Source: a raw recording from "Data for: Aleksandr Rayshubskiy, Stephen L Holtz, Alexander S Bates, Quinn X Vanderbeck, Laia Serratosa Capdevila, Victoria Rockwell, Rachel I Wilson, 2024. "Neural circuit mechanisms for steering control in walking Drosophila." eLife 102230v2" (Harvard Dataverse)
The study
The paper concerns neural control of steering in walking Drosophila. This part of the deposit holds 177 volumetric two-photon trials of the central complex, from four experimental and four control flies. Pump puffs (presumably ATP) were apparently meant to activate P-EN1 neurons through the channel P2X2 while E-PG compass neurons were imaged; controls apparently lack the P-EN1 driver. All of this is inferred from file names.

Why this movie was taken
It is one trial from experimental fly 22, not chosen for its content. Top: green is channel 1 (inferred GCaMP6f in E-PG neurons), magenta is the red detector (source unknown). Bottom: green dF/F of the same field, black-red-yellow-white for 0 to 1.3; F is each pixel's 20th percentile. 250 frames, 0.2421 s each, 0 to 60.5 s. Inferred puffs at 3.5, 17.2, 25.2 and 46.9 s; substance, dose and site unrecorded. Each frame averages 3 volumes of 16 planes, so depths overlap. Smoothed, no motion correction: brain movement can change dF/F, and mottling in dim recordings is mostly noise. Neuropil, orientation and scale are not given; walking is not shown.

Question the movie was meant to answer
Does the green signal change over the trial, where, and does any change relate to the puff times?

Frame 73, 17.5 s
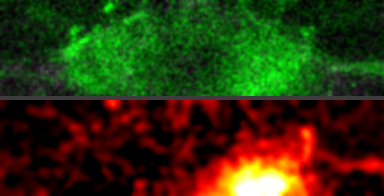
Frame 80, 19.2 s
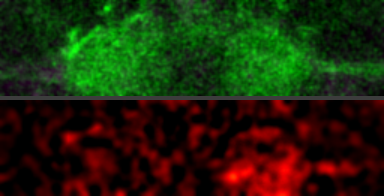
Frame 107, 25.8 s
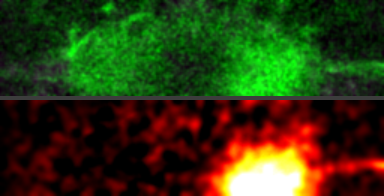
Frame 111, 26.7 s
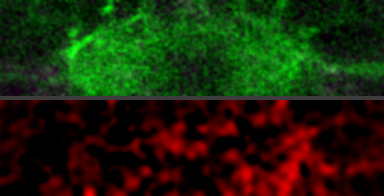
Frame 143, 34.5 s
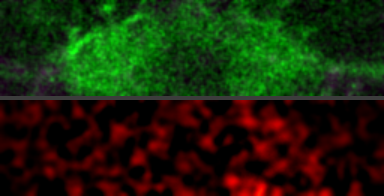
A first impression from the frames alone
All four puffs coincide with abrupt E-PG bursts in the same flank, stronger than any unprompted rise, and the strongest of them does not follow the longest rest between puffs. The frames show a compact rise at each inferred puff: near 1 dF/F at 3.6 s and above the 1.3 ceiling after the other three. The notes give single-frame steps of 0.7-0.8, against at most about 0.45 without a puff. The third burst is the most extensive, although it comes only about 8 s after the second and starts from the flank's deepest silence. If P2X2 desensitization or ATP depletion set the size, a smaller third response would be expected. I infer that network state, such as release from inhibition, or variable delivery scales the burst. With four events this is only suggestive.

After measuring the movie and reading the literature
Puffs drive compass bursts at one fixed spot
In this trial each of four chemical puffs makes the fly's compass neurons light up at the same place within about half a second, which is the published, intended effect of the experiment; why some bursts are bigger than others is not settled.

Compass (E-PG) neurons in the fly's ellipsoid body carry a bump of activity that stands for heading. What could not be tested comes first: puff duration, walking and the out-of-field part of the ring are unavailable, so the cause of size differences between bursts stays open.

What is seen: 4 of 4 puffs in this trial are followed by a rise in one flank larger than any unprompted rise, whichever baseline is used. Core peaks are 0.79, 1.37, 1.45 and 0.96 dF/F, against at most 0.62 unprompted. This holds for the lower flank and cut-off edge; higher up, bursts 1 and 4 do not clearly stand out. Random puff times almost never match the four together (p = 0.00015). The opposite flank stays flat, shifts are small, and red is mostly bleed-through. Averaging volumes and planes could alter step sizes but not create one-sided, puff-locked rises.

Over four driver-bearing movies from three flies, 13 of 14 tested puffs exceed every unprompted rise at the movie's responding tile; in two control movies 0 of 15 do. The controls are not perfectly quiet: one puff coincides with a sizeable rise, another passes a tile-wide limit, and one control's mean is p = 0.095. In fly 19, with more of the ring in view, five of six puffs coincide with a fall on the left as the right rises.

The source paper already explains this. ATP ejected in the bridge excites P-EN1 neurons, the bump jumps, controls rarely do so, and it lands in the same place each time. That this file is such a trial is inferred from its names, and a 'jump' is inferred here because the ring is cropped.

Size: burst 3 follows the shortest rest and has the highest peak and area, but leads burst 2 by about one noise s.d.; burst 2 has the larger integral and higher peaks in some rows. Over three movies, peak does not follow the interval (r = 0.08, p = 0.83, 10 intervals), too few to exclude desensitization. A tendency for smaller bursts at an already active site is not significant (r = -0.44, p = 0.18, 13 puffs). Fly 19 carries it (p = 0.033), losing significance without one weak puff (p = 0.13), and fly 23 goes the other way. Variable delivery is equally live, since Methods allow 50-100 ms pulses. Release from inhibition is untested.

The nearest opened paper is the source paper, PMC12279373; only the unexplained amplitude order is left. The finding is ordinary.

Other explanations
1. Coincidental spontaneous bump passage: under 1% for all four. Single coincidences do occur: control fly 02 at 3.5 s (rise 1.07, p = 0.025), below that movie's unprompted maximum of 1.35.
2. Driver-independent ATP or pressure effect: about 3%. 0 of 15 control puffs exceed the unprompted maximum at the best tile. Against a clean negative: fly 02 mean p = 0.095; fly 04 puff 1 p = 0.014; fly 02 at 57.1 s reaches 3.8 s.d. in some tile against a 95% limit of 3.2, one of 15. Only two controls opened; the fly 04 best tile is dim, and fly 02 is spontaneously active, so its sensitivity is lower.
3. Movement, focus or dye: under 2%.
For amplitude order:
A. Interval alone (desensitization or depletion): not supported; pooled within-movie r = 0.08, p = 0.83, 10 intervals. Within fly 22 the order runs opposite to recovery (3 intervals), but fly 19 is +0.4 (5) and fly 23 +1.0 (2), in the direction recovery predicts. Too few to exclude it.
B. Network state as a contributor: about 30%. Peak v pre-puff level pooled r = -0.44, p = 0.18, 13 puffs. Fly 19 rank r = -0.89, exact p = 0.033 (n = 6), but -0.80, p = 0.13 without the weak puff; fly 22 -0.40 (n = 4); fly 23 +0.5 (n = 3), against.
C. Variable delivery as a contributor: about 45%, from the stated 50-100 ms and 10-20 psi range; untestable here.
D. Cropping: the maximum sits on the cut-off edge, so how much of a burst is in view could change ranking between bursts 2 and 3. Plausible, untested.
E. Release from inhibition: untested; nothing here measures it.

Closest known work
PMC12279373 (opened): nearest. Same dataset and same effect, including the fixed landing site and timing to maximise jump size. Left over: only the per-puff burst amplitude order, which is unexplained and not established as a finding. 
Green et al. 2019, cited there for the method: the id I recalled was not in the open collection; Green et al. 2017 likewise. Neither read. 
PMC5440168 (not opened, abstract opening): P-EN turn signals to compass neurons, no ATP puffs mentioned there. 
PMC10881397 (opened by passage): ATP and P2X2 in the protocerebral bridge but in PFL2 cells, with electrophysiology and behaviour. 
PMC10881393 (opened by passage): no P2X2 match. PMC12778575 (opened): no match.

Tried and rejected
Movement or focus; dye in green; display clipping (top panel used); chance timing; choice of dF/F baseline (three percentiles, same counts); driver-independent response (two controls); interval as determinant of size (no relation); pre-puff level as determinant (not significant pooled). Averaging three volumes and 16 planes cannot create puff-locked, one-sided rises, but it makes single-frame steps depend on puff phase within the frame and blends depths, so step sizes were not used for ranking. Not testable: puff duration, walking, out-of-field bump, remaining trials, no-puff movies (five-movie limit used).

